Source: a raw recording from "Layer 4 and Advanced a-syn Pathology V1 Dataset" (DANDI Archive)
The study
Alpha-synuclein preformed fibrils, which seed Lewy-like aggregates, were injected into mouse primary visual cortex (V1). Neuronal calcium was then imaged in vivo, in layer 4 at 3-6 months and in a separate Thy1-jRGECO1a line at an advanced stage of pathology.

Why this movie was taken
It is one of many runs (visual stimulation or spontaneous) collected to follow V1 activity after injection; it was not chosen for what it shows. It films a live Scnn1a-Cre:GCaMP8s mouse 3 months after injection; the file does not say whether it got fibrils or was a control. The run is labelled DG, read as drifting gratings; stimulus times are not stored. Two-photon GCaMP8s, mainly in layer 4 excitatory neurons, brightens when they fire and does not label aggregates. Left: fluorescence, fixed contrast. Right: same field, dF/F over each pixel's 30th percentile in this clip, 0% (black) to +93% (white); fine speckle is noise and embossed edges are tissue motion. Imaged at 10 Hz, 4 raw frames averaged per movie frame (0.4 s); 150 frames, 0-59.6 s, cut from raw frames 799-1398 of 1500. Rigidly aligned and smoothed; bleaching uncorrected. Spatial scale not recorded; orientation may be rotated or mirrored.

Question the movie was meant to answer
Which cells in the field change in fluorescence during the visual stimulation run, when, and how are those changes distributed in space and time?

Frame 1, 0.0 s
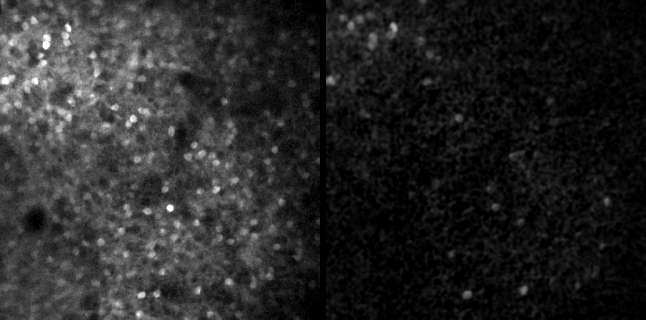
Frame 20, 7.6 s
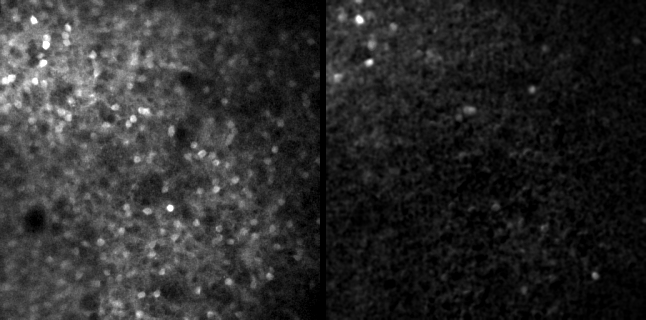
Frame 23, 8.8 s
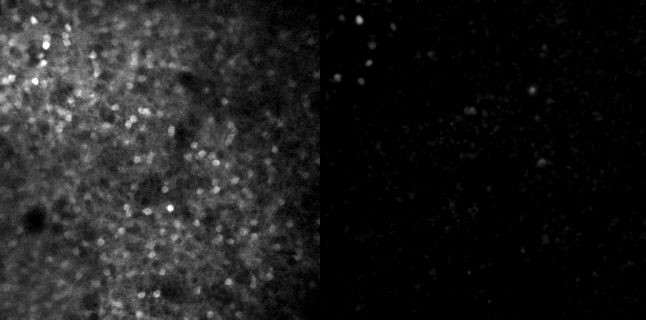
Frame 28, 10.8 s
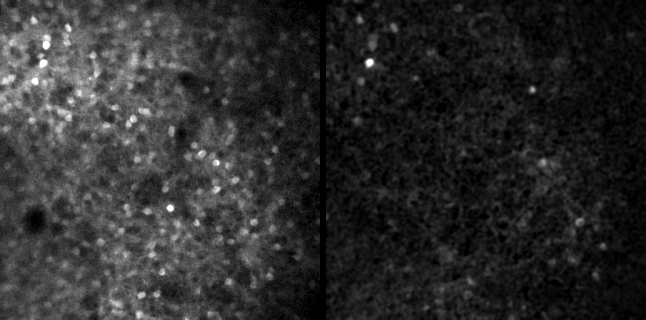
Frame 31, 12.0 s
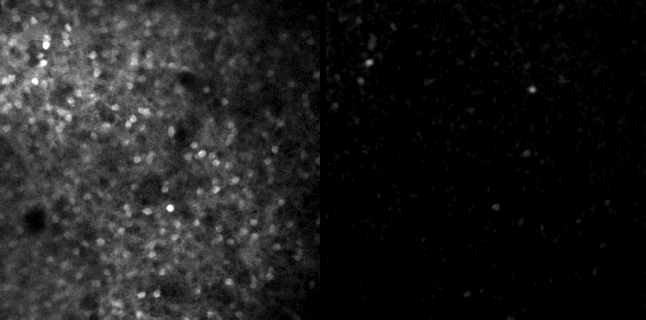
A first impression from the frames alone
The neuropil haze cycles every 4.0 s, but individual cells do not clearly follow. From the earlier analysis in the summary: the shared neuropil signal has a 4.0 s period explaining about a quarter of its faster fluctuation. The same period fits best in four other grating-labelled runs and is absent from this mouse's spontaneous run. Seen: broad rises occur near 3.2, 7.6, 10.8, 14.8 and 40.0 s. Inference: this probably gives the missing stimulus cadence. The gap between a periodic haze and staggered somata suggests that summed synaptic or axonal input is entrained while single-cell output is selective. Out-of-plane light also contributes to the haze.

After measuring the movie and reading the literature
Background glow in visual cortex repeats every 4 seconds
In this mouse's visual-stimulation runs, the diffuse calcium glow between neurons rises and falls every 4 seconds, probably following the repeating picture shown to it; the movie cannot tell whether individual cells ignore that rhythm.

When a mouse watches gratings, each cell in primary visual cortex answers mainly its preferred orientation, while the tissue around it pools many fibres and out-of-focus cells and answers most of them. The first reader saw the diffuse glow cycle every 4 s, took this for the missing stimulus timing, and thought that single cells do not follow.

The missing tests come first: I had no stimulus log, laser-off control or second spontaneous run, so the cause is inferred.

The cycle itself holds. With drift slower than 10 s removed, the main-run neuropil has a line at 4.0 s, 13.5 times the local background, and the first half predicts the second without shifting (r 0.54). All 5 DG-labelled movies, from four mice, have it as the top fast period; mouse 1270 is marginal and loses it after full motion regression. The one spontaneous run lacks it, and would have shown a main-sized cycle at 10 of 10 phases, though a 1270-sized one at only 5 of 10. Slower changes near 11-12 s are larger in the main run, so 4 s is its main fast rhythm only.

Processing is unlikely to have made it: the spontaneous run had the same averaging, alignment and filtering, and averaging passes only 10-12% of a faster rhythm that could fold to 4 s. The excerpt is 60 of 150 s, so the rest of the run is untested. Main-run shifts lack the line; image sharpness cycles, as added haze would cause, but axial motion is not fully excluded. Screen light adds equal counts everywhere; dark pixels change about a quarter as much as bright ones, so a leak supplies at most about 24%. I put grating cadence at about 0.88.

The claim about cells is not established. Of 217 cells, 68% carry the line before neuropil subtraction and 42 (19%) after it, against 2 of 229 in the spontaneous run. That looks like following, but haze alone, simulated with no somatic response, leaves 24-30%; the observed share exceeds this only in 1270. Conversely, simulated cells answering one trial in eight, even at 100% dF/F, were found 5% of the time, while 10% responses on every trial were found 93% of the time. The fold is almost blind to selective cells, so neither following nor ignoring is shown. Averaging over selective cells would give the same gap.

The phenomenon is known: in layer 2/3, grating-evoked neuropil is more reliable than neighbouring somata (PMC5519560), and layer 4 neuropil and somata can dissociate (PMC6971207). What remains new is a probable trial cadence for anyone reusing these files. Injection status is unknown, so nothing here bears on synuclein.

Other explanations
1. Monitor light leaking into the detector: a uniform leak adds equal counts everywhere, but the darkest 1% of pixels change by 82 counts against 337 in bright tissue in the main run, capping an additive part at about 24% there and 9-27% in the other DG runs. A small leak is not excluded: the main-run intercept against brightness is 92 for the 4 s cycle and 39 for other fluctuations. About 0.05 as main cause.
2. Motion, including axial: no 4 s line in main-run shifts, but x shift reaches 4.1 in two other runs and sharpness cycles. Added haze lowers contrast, so sharpness is expected to cycle, but axial motion cannot be fully excluded. About 0.04.
3. Processing or instrument: averaging 4 raw frames can fold a 2.25 or 2.75 Hz rhythm to 4 s, but passes only 10-12% of it, and the spontaneous run had the same averaging. Alignment and 10 s filtering were also the same there. About 0.03.
4. Stimulus-locked arousal or running rather than vision: no behaviour data; it would still follow the stimulus.
5. For the haze/cell gap, plain averaging: the mean of many selective cells cycles although each answers few trials. The movie cannot tell this from entrained input; averaging is simpler, about 0.6.

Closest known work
Nearest: PMC5519560 (opened, passages): mouse V1 layer 2/3, OGB and GCaMP6s, drifting gratings. Neuropil patches respond more reliably than neighbouring cells, are highly correlated to at least 200 um, and are not a simple sum of nearby cells. Same: grating-driven, field-wide neuropil. Differs: layer 2/3, known stimulus times, no fibril study. What is left as new is only a probable trial cadence for these files. 
PMC6971207 (opened, passages): Scnn1a-Cre layer 4 GCaMP6f, phase-reversing gratings, one-photon endoscopy; layer 4 neuropil and somatic responses change in opposite directions with familiarity. Same: cell class, haze and somata dissociated. Differs: a plasticity effect, timed stimuli. 
PMC8643497 (opened, passages): alpha-synuclein seeding from the striatum with in vivo cortical calcium imaging; neuropil treated as contamination in the passages read. Not the source of this movie.

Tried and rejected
Recovering an orientation sequence from trial-by-trial cell patterns: the lag-1/lag-2 alternation also appears in the spontaneous run, so it is probably a filter effect; no reliable 8-trial repeat. 
Loose event-onset histogram included motion frames; stricter events left few. 
Reading cells with 4 s residue as true followers: rejected in 4 of 5 DG runs, where haze alone gives as many or more. 
Injection made after neuropil correction was unfair, as subtraction also removes shared responses; replaced by injection before correction. 
The simulation overstates haze residue in population means (main 2.4 observed, 17.7-33.8 simulated), so it is a warning about the test, not a calibrated null.

